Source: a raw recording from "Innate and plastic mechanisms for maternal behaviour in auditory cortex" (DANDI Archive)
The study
Pups away from the nest emit ultrasonic distress calls, and virgin females can learn to retrieve them while co-housed with a mother and litter. The authors imaged calcium in excitatory or inhibitory auditory cortex neurons of female mice during pure tones, recorded pup calls and calls morphed faster or slower, asking how much sensitivity to calls is innate and how pup experience and oxytocin shape it.

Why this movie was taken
It is one of many recordings made at successive stages (naive baseline, first retrieval, later). This C57BL/6 virgin, co-housed and tested for retrieval every 12 hours, had just begun to retrieve. Prototypical calls (those with the most common interval between syllables) were played; sound times are not stored. One grey panel shows in vivo two-photon imaging of a calcium indicator (type not recorded) in excitatory neurons; cells brighten as calcium rises with firing. The clip is a 59.14 s excerpt (raw frames 456-689 of 1220, about 3.9 per second), with a 3-frame (0.8 s) running mean, slight smoothing, fixed contrast, and no motion or bleaching correction. Scale is not recorded; the picture may be rotated or mirrored. The excerpt was not chosen for its content and may be uneventful.

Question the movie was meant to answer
Does calcium in individual excitatory neurons change while prototypical calls are played at this stage, and in which cells?

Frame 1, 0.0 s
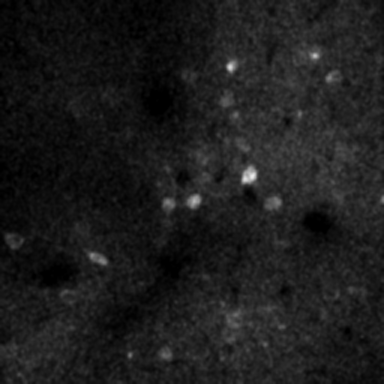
This is a patch of auditory cortex in a living virgin female that has just begun retrieving pups, with a calcium indicator carried by its excitatory neurons. When such a neuron spikes, voltage-gated channels admit calcium, the indicator brightens within a fraction of a second, and the signal decays more slowly as calcium is pumped out. Thalamic and cortical inputs drive these cells, while local inhibition, whose cells are not labelled here, normally keeps firing sparse. The experiment asks which neurons respond to prototypical pup calls; the study proposes that pup experience and oxytocin shape that tuning.

At this moment about a dozen cell bodies stand out from a dim neuropil of labelled dendrites and axons. A few, including one very bright soma near the centre, are filled throughout; others, such as one at the far edge, show a ring of cytoplasm around a darker nucleus. Filled nuclei can mean heavy indicator expression or a cell in poor health, so brightness alone does not show firing. The large dark areas are probably blood vessels, which exclude indicator and shade tissue beneath them. A single frame cannot separate resting fluorescence from activity, so this serves as the reference: cells must rise and decay from here to count as active.

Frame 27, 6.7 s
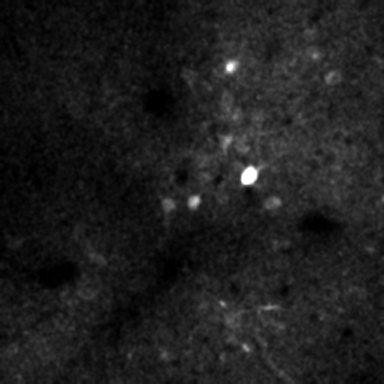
The central neuron fires a strong burst. Its soma first fades over about four seconds to a dim body, so its filled look at the start was mostly calcium left from earlier firing. At 4.7 to 4.9 s it returns as a bright ring of cytoplasm around a darker nucleus, and by about 5 s it saturates the display and stays so at 6.7 s. A long dendrite lights up with the soma and is nearly gone by 6.2 s. Back-propagating spikes open voltage-gated calcium channels along such branches in other layer 2/3 pyramidal cells (PMC8979587), and thin processes clear calcium faster than a soma.

The cluster neighbour toward the long vessel starts about a second earlier, peaks near 4.4 s and is already decaying, while a neuron farther up peaks at 4.6 and again near 6.4 s, so the cells are not locked together. The faint ring cell at the edge near the lower vessel decays within about two seconds of the start, as calcium clearance would. At 6.7 s a triangular soma above the central neuron and several thin segments in the lower tissue are rising. The tissue jerks sideways slightly near 6.2 s, but two steady somata keep their brightness to within about 10%, so these are probably new activity. Without sound times, no response can be assigned to calls.

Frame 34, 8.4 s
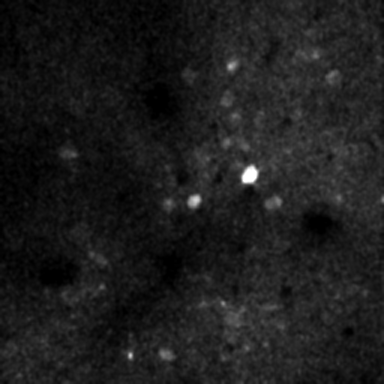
Several small structures fire brief bursts one after another while the central neuron still holds high calcium. Its soma has stayed saturated since about 5 s, so either it keeps spiking or a large load is clearing slowly; because the display is clipped, a decay could be hidden. The neuron farther up dims gradually after its second peak, as expected when calcium is pumped out.

The triangular soma above the central neuron peaks near 7.2 s and loses most of its signal within a second. Thin segments in the lower tissue peak at the same moment and fade with a time constant of about 0.8 s; three separated pieces rise and fall together, so they are probably branches of one active neuron weaving through the plane. As they fade, the low soma rises to a peak near 7.7 s, followed by a small bright process beside it near 7.9 s, and both then decay. Each rise is abrupt and each fall gradual, and the steady somata hold their level, so staggered spiking explains the sequence better than a change of depth. The central dendrite had already dimmed before it began. A brief coordinated input is possible, but no call time is known.

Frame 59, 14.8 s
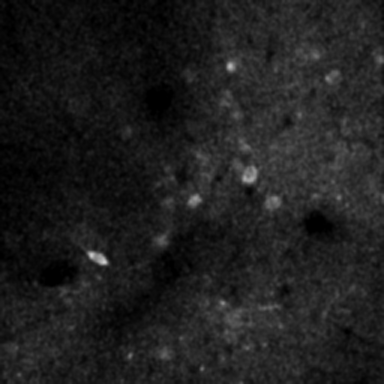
The central neuron's long burst is ending as a new cell becomes active. The central soma stays saturated until 9.5 s, then dims steadily to about 14 s, so calcium is being removed faster than spikes admit it and firing has stopped or dropped sharply. During this decay the soma looks filled, its core brighter than its rim by about a fifth near 10.7 s and nearly even by 13.3 s. The nucleus therefore also carries indicator signal and seems to lose calcium late. At 14.8 s the rim brightens first and a ring reappears, a small renewed rise that probably marks a few new spikes.

A spindle-shaped cell beside the lower vessel, barely visible until 10.5 s, rises by 11.8 s and peaks near 12.5 s, with a thin process extending from one end. It dips at 13.8 s and brightens again at 14.8 s, as renewed firing would make it do. Near 14.0 s the same thin segments in the lower tissue flash together again, which supports one repeatedly active neuron there. A faint soma between the spindle cell and the cluster appears at 14.8 s. Activity remains sparse and staggered, with no link to calls established.

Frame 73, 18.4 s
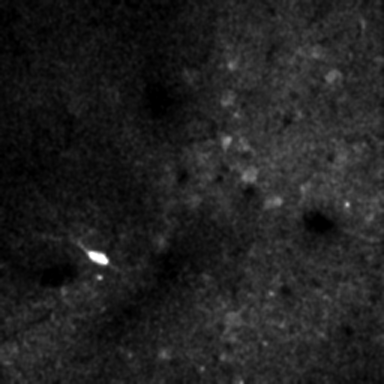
The spindle-shaped neuron beside the lower vessel enters a second, stronger bout of firing. Its calcium rises to 16.1 s, eases by 17.2 s, then climbs until the soma saturates at 18.4 s. A rise after partial decay means new spikes are adding calcium faster than pumps remove it. The process at one end extends farther and a fainter one shows at the other, probably dendrites loaded by back-propagating spikes. A bright spot beside the soma has brightened at each of its bouts so far, so it is probably another of its branches, although no connection is visible.

Near the upper vessel, another soma brightens at 15.4 s and fades by 17.2 s, the shape expected of a short burst. The faint soma between the spindle cell and the cluster is confirmed: it peaks near 15.2 s, then declines.

The central neuron dims after its small rise near 15 s, consistent with clearance. The triangular soma above it, active at 7.2 s, brightens abruptly at 17.0 s and is rising again at 18.4 s. Fluorescence of the diffuse neuropil also rises at 18.4 s, which suggests a wider, mild increase in input or firing. It still cannot be tied to calls.

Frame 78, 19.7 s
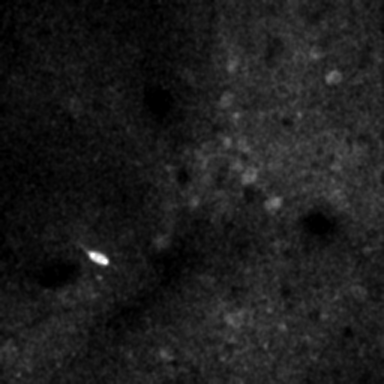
The spindle-shaped neuron's second burst is easing. Its soma stays saturated to about 18.9 s, then dims by 19.7 s, enough for its interior to show uneven brightness. Its calcium is still far above the level at 10.5 s, when the cell was barely visible, so clearance has only begun. Its process shortens and the adjacent spot has lost most of its signal by 19.7 s, faster than the soma, as expected of thin branches with a large membrane area for their volume.

The triangular soma peaks near 18.9 s and falls most of the way back by 19.7 s, ending its second brief burst in this bout. The diffuse neuropil signal that rose at 18.4 s declines over the same second. The steady somata near the far vessel and in the upper tissue do not change, and no widespread loss is seen, so a shared fall in firing explains the dimming better than movement in depth. No new cell is clearly recruited.

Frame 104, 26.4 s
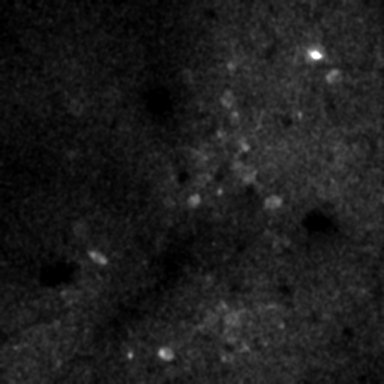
Firing passes through several excitatory neurons in turn. The spindle-shaped cell dims until 20.7 s, saturates again with extended processes at 22.0 s, then fades to a modest level by 26.4 s. Its soma and process fall and rise together, so this is a third bout of firing. The gradual fade, with a time constant near three seconds, fits calcium clearance after spiking slows.

Meanwhile the upper soma of the central cluster flashes at 20.7 s and is mostly dim by 23.0 s, a brief burst. Its neighbour just below, which also fired near 4.4 s, rises from 24.3 s, peaks near 24.8 s and decays.

Between 25.7 and 26.4 s, a previously faint small cell in the upper tissue saturates while the ring cell beside it stays steady, which favours spiking. A spot in the central cluster brightens briefly near 25.8 s. The low soma and the small process beside it begin to brighten at 26.3 s, as they did at 7.7 s, with the steady somata again unchanged. Shared input could explain these near-coincident starts, but without sound times they cannot be called a response to calls.

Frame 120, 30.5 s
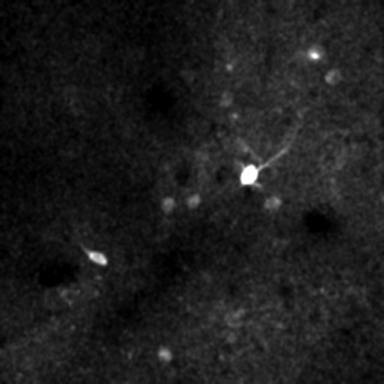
The central neuron fires another strong, abrupt burst, its first since the one that began near 4.8 s. Its soma is dim at 29.7 s, shows a bright ring around a darker nucleus at 29.9 s and is saturated by 30.5 s. Dendrites light up on several sides, including the same long curving one seen in the earlier burst, probably because back-propagating spikes open calcium channels along them. Nearby somata stay steady or dim slightly, so a depth shift is a poor explanation.

Before this, a soma beside the central cluster rises from near invisibility, peaks near 27.9 s with short processes showing, then decays over about three seconds, as expected when calcium is cleared after a brief burst. Its neighbour brightens slightly by 29.2 s, then eases. The low soma saturates at 27.1 s and fades with a time constant near one second. The separated thin segments beyond it flash together at the same time, a third repeat of the pattern at 7.2 and 14.0 s, which supports branches of one active neuron.

The spindle cell brightens steadily to 30.5 s as its process reappears, probably another bout, while the upper cell decays. Activity remains staggered, with no established link to calls.

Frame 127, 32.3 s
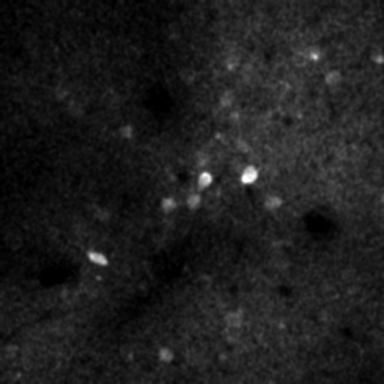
Activity passes from one excitatory neuron to a neighbour. The central neuron has stopped or sharply slowed its firing: its soma stays saturated to 31.2 s, then dims enough to show uneven brightness inside. Its dendrites fade earlier, the long one shrinking to a stub by 31.2 s while most other somata hold steady. That order fits faster calcium clearance in thin processes, with their large membrane area for their volume, though clipping could hide an early somatic decline.

In the cluster beside it, the neuron that flashed at 20.7 s fires again. It emerges as a faint ring of cytoplasm around a darker nucleus at 31.7 s and is near saturation by 32.3 s. A progressive rise while the steady somata change little favours spiking.

A faint soma near the upper vessel, active at 15.4 s, brightens modestly by 32.3 s, and a cell at the edge of the upper tissue starts to rise at the same time, so more than one cell is being recruited. The spindle cell peaks near 31.5 s and dims as its process disappears, consistent with clearance. The sequence alone does not show that one cell drives the other.

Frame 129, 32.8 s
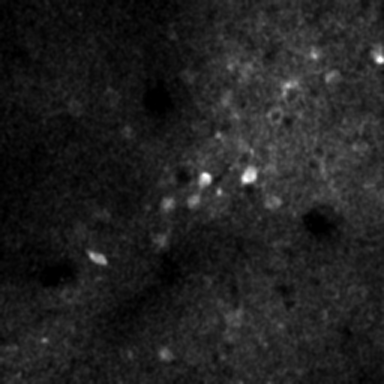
A widespread burst of activity sweeps the upper tissue, the clearest shared event so far. Within about 0.8 s, some 14 of 84 fluctuating cells and processes begin to brighten together, more than expected if each kept its own rhythm at random times. They include the edge cell, which nears saturation, a patchy soma or process in the upper tissue, a ring-shaped neuron with a dark nucleus, a soma by the long vessel and a spot near the central cluster. The surrounding neuropil brightens by about a fifth, as it would if many labelled dendrites and axons took up calcium at once. Round dark gaps there stand out mainly because the tissue around them brightens: one keeps the same darkness while its surround rises.

A shift in depth is a weaker explanation, since most persistent structures hold their level and the clear losers, the spindle cell and the small upper cell, were already decaying. The upper cluster neuron peaks and the central neuron continues its decline. Shared input, possibly sound, or a change in arousal could recruit these cells together, but no call time is known and the running mean hides their order.

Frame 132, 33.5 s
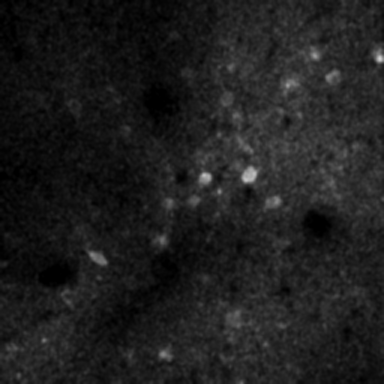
The shared event is ending, and calcium is falling in most of the cells it recruited. The central neuron and the upper cluster neuron dim from near saturation while keeping their outlines, so both have probably stopped or slowed firing. The steady soma just below and beside the central neuron holds or brightens slightly, which argues against a general loss of signal. Both bright neurons remain well above resting level, as expected when a large calcium load is only beginning to be pumped out.

The edge cell, the patchy upper body, the ring-shaped neuron and the spot near the cluster decline as well, and the neuropil around them dims. The soma beside the long vessel is among the last to peak, near 33.2 s. A single return of the tissue to its former plane should reverse the whole group together; these different timings suggest calcium clearance in separate cells instead. The small upper cell and the spindle cell continue their own decline from earlier bursts. I see no new burst.

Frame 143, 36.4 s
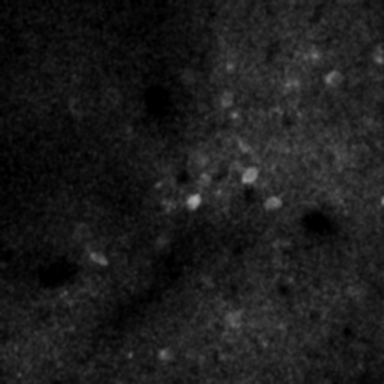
The lower neuron of the central cluster fires a burst as its two bright neighbours wind down. It also fired near 4.4 and 24.8 s; here it is faint through 35.8 s, then nearly saturates by 36.4 s. It keeps its place while most nearby somata hold or dim, so a rapid calcium load from several spikes is the likely cause.

The upper cluster neuron loses most of its brightness by 34.6 s and is close to background by 36.4 s, while the central neuron dims only gradually. The central neuron may have taken up more calcium, clear it more slowly or still fire occasionally.

Near 35.0 s the edge cell and the ring-shaped neuron brighten together a second time, about 2.3 s after their first rise, and then fade. The edge cell's second peak is smaller, as a weaker repeat of the same input would make it. The spindle cell and the soma beside the long vessel decline steadily, consistent with clearance. After the shared event near 32.8 s, activity is again staggered, and neither pattern can be tied to calls.

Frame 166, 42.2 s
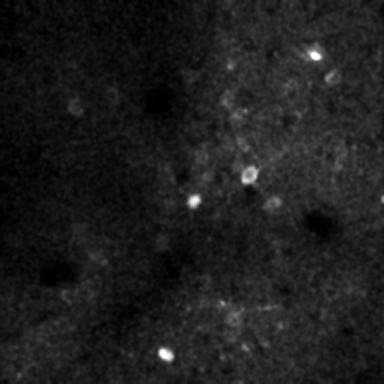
Three separated excitatory neurons begin firing within about a second of each other at the end of this interval. Between 41.2 and 42.2 s the low soma saturates, the small upper cell that burst at 26.4 s goes from faint to saturated, and last the central neuron, almost lost at 41.2 s, returns as a bright ring of cytoplasm. That ring has marked the first moment of its earlier bursts too, so it probably means calcium reaching the cytoplasm before the nucleus. Common input could explain the timing, but these are fewer cells than near 32.8 s and none can be tied to a call.

Earlier, the lower cluster neuron extends its burst, saturating at 37.4 s, easing, then saturating again from 38.8 s with a short process before declining from about 41.5 s. Its upper neighbour has a smaller rise near 39.1 s. The low soma also flashes near 38.2 s, supporting repeated bouts there, and the triangular soma does so near 37.6 s. The thin segments in the lower tissue light up together near 40.6 s and fade by 42.2 s, a fourth repeat of the same set, so active dendrites are the better reading. The spindle cell has one brief weak burst near 36.9 s, then sinks to near background.

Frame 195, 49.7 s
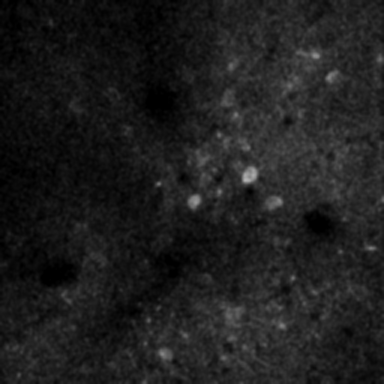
The central neuron fires a third strong burst. By about 42.6 s its soma saturates and its long dendrite lights up, pointing away from the cluster, while the steady soma beside it barely changes. The dendrite is gone by 44.8 s, but the soma stays saturated to about 46.8 s and then dims. That order again fits faster calcium clearance in thin processes. As it dims, its core is up to a sixth brighter than its rim near 48.5 s, the reverse of the ring seen at onset, as if nuclear calcium lagged the cytoplasm.

The low soma and the small upper cell are already decaying as this neuron peaks, so their overlap at 42.2 s looks like staggered bursts, though shared input remains possible. The lower cluster neuron eases, jumps again near 45.4 s and then declines, a further brief bout. A small soma beside the upper vessel appears at 44.6 s and fades by 48.4 s, also a short burst, and the triangular soma flashes near 48 s.

In the last half second many fine spots in the lower tissue brighten along with the neuropil there, while steady somata hold. This probably marks calcium entering many small processes at once. No call link is established.

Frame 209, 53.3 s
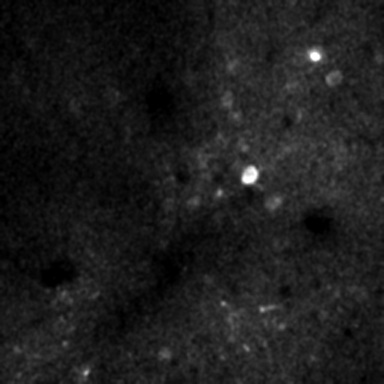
A second widespread event opens this interval. Around 49.5 to 50.4 s some 17 of 84 fluctuating cells and processes begin to brighten within about 0.8 s, again more than random timing would give. Two patchy upper bodies, two spots in the central cluster, the edge cell and the soma by the long vessel are among them, and several of these also took part near 32.8 s. None of the persistent structures is lost as they rise, and the lower cluster spot fades with a time constant near two seconds, as calcium clearance would, so firing or active dendrites explain the event better than movement. A recurring group suggests shared input, including possible sound-driven input.

Then two separated neurons fire strong bursts at nearly the same time. Between 52.0 and 52.7 s the central neuron jumps from a slowly decaying level to saturation and shows short dendrite stubs; over the same step the small upper cell also saturates. They started within a second of each other near 42 s too, but each has burst without the other, so a fixed link is not shown. The 0.8 s running mean blurs their order.

The lower cluster neuron decays to a faint level. The thin segments low in the tissue begin to brighten again near 52.7 s.

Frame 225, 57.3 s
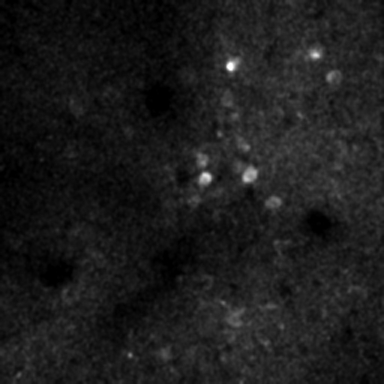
Firing is handed on again, with new bursts starting while the earlier pair winds down. The central neuron and small upper cell that saturated by 52.7 s both dim gradually while keeping their positions, as expected when calcium is pumped out after spiking. The central neuron shows fine dendrite stubs to 54.5 s and loses them by 56.1 s, while its soma is still bright.

In the cluster, the soma toward the upper vessel brightens by 54.7 s. The upper cluster neuron just below it jumps between 54.5 and 55.3 s, dips, then peaks again near 56.8 s, with renewed spikes. The upper neuron that was bright in the first seconds follows after a long quiet spell, rising at 56.6 s and saturating by 57.3 s while the steady ring cell holds its level, which favours spiking over refocusing.

Low in the tissue, the separated thin segments flash together at 54.2 s, the strongest of five such episodes, and fade over about two seconds. Their matching time course each time makes branches of one repeatedly active neuron the best reading. These onsets are staggered and cannot be tied to calls.

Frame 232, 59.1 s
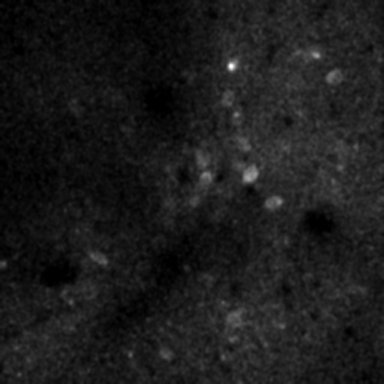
Calcium falls across the recently active neurons, and no strong new burst appears as the excerpt ends. The upper cluster neuron drops from near saturation to a modest level, mostly by 58.4 s, while the central neuron beside it dims only slightly and looks filled, its core again brighter than its rim. The upper neuron that fired at 57 s loses part of its signal within about a second, then holds well above its resting level, so it may still be firing at a lower rate. The small upper cell sinks most of the way toward its quiet level. The steady ring cell holds throughout, and only the cells just named lose brightness, so clearance explains the decline without movement.

The spindle cell beside the lower vessel starts to brighten from 58.6 s after more than ten quiet seconds, probably renewed firing cut short by the end of the clip.

Over this minute, individual excitatory neurons clearly changed calcium, mostly in staggered bursts, with two widespread events near 32.8 and 50 s. Without sound times, the movie cannot show which, if any, were evoked by calls.

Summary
Excitatory neurons in auditory cortex carry a calcium indicator. Spikes open voltage-gated calcium channels, the soma brightens, and pumps then clear the calcium over seconds. Inputs from thalamus and cortex drive these cells, while unlabelled inhibitory cells normally keep firing sparse.

Over this minute a small set of neurons fired strong, mostly staggered bursts. One central neuron burst four times, from about 4.8, 30, 42.2 and 52.3 s, each time lighting the same dendrite or its stubs. Its cluster neighbours fired separately: the upper one near 20.7, 32.4 and 55 s, the lower one near 4.4, 24.8, 36.4 to 41 and 45.4 s. A spindle-shaped cell fired in bouts from 11.8 s, saturating at 18.4 and 22.0 s, then sank to near background by 42.2 s. A small upper cell saturated near 26.4, 42.2 and 52.7 s, and the low soma flashed repeatedly. Thin segments in the lower tissue flashed together five times, probably branches of one neuron. Two wider events, near 32.8 and 50 s, recruited more cells and processes at once than chance timing predicts, with the neuropil brightening too. Many other cells changed little. The tissue jerked sideways by a small fraction of a soma's width a few times; no large depth shift was evident, though small ones cannot be excluded.

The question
The movie answers this partly. Calcium does change in individual excitatory neurons. The central neuron is dim at 29.7 s and saturated at 30.5 s; the spindle cell is saturated at 18.4 s and nearly gone at 42.2 s; the low soma goes from faint at 18.4 s to saturated at 42.2 s. A soma beside the central neuron and the ring cell in the upper tissue stay steady throughout, which rules out a general change in signal.

Whether calls caused any burst is not answered. Without sound times, evoked and spontaneous firing look alike, and the 0.8 s running mean blurs onsets. Nor can one excerpt show what is particular to first retrieval: similar widespread coincidences occur in a recording from another mouse at this stage and in this mouse before it met pups.

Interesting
1. The central neuron's nucleus lags its cytoplasm. At burst onset the core is dimmer than the rim (ratio 0.75 to 0.87 at 4.7, 29.9 and 42.2 s); during decay it is brighter (up to about 1.2 near 10.7 and 58.6 s). A random focus change would not follow every burst, so confidence is moderate, though clipping hides the peaks. Late, lasting nuclear calcium could link bursts to gene expression. In hippocampal neurons calcium crosses the nuclear envelope without measurable delay (PMC1950097), so diffusion distance or slower clearance inside the nucleus may explain the lag. Fast, unclipped imaging with a nucleus-targeted indicator would test it.

2. The spindle-shaped cell, with processes at both ends (18.4 s), is unusual for a pyramidal neuron. It could be a tilted pyramidal cell or off-target labelling of a bipolar interneuron. The shape is clear; the identity is a guess. A depth stack and post hoc staining for GAD67 and VIP would settle it.

3. The same group, including a patchy upper body, a cluster spot, the edge cell and the soma by the long vessel, brightens near 32.8 and again near 50 s. The patch and the spot follow each other closely all minute (correlation 0.90). They could be an ensemble sharing input from calls, arousal or movement; two events cannot decide. Aligning repeats to sound times and to video of the animal would test it.

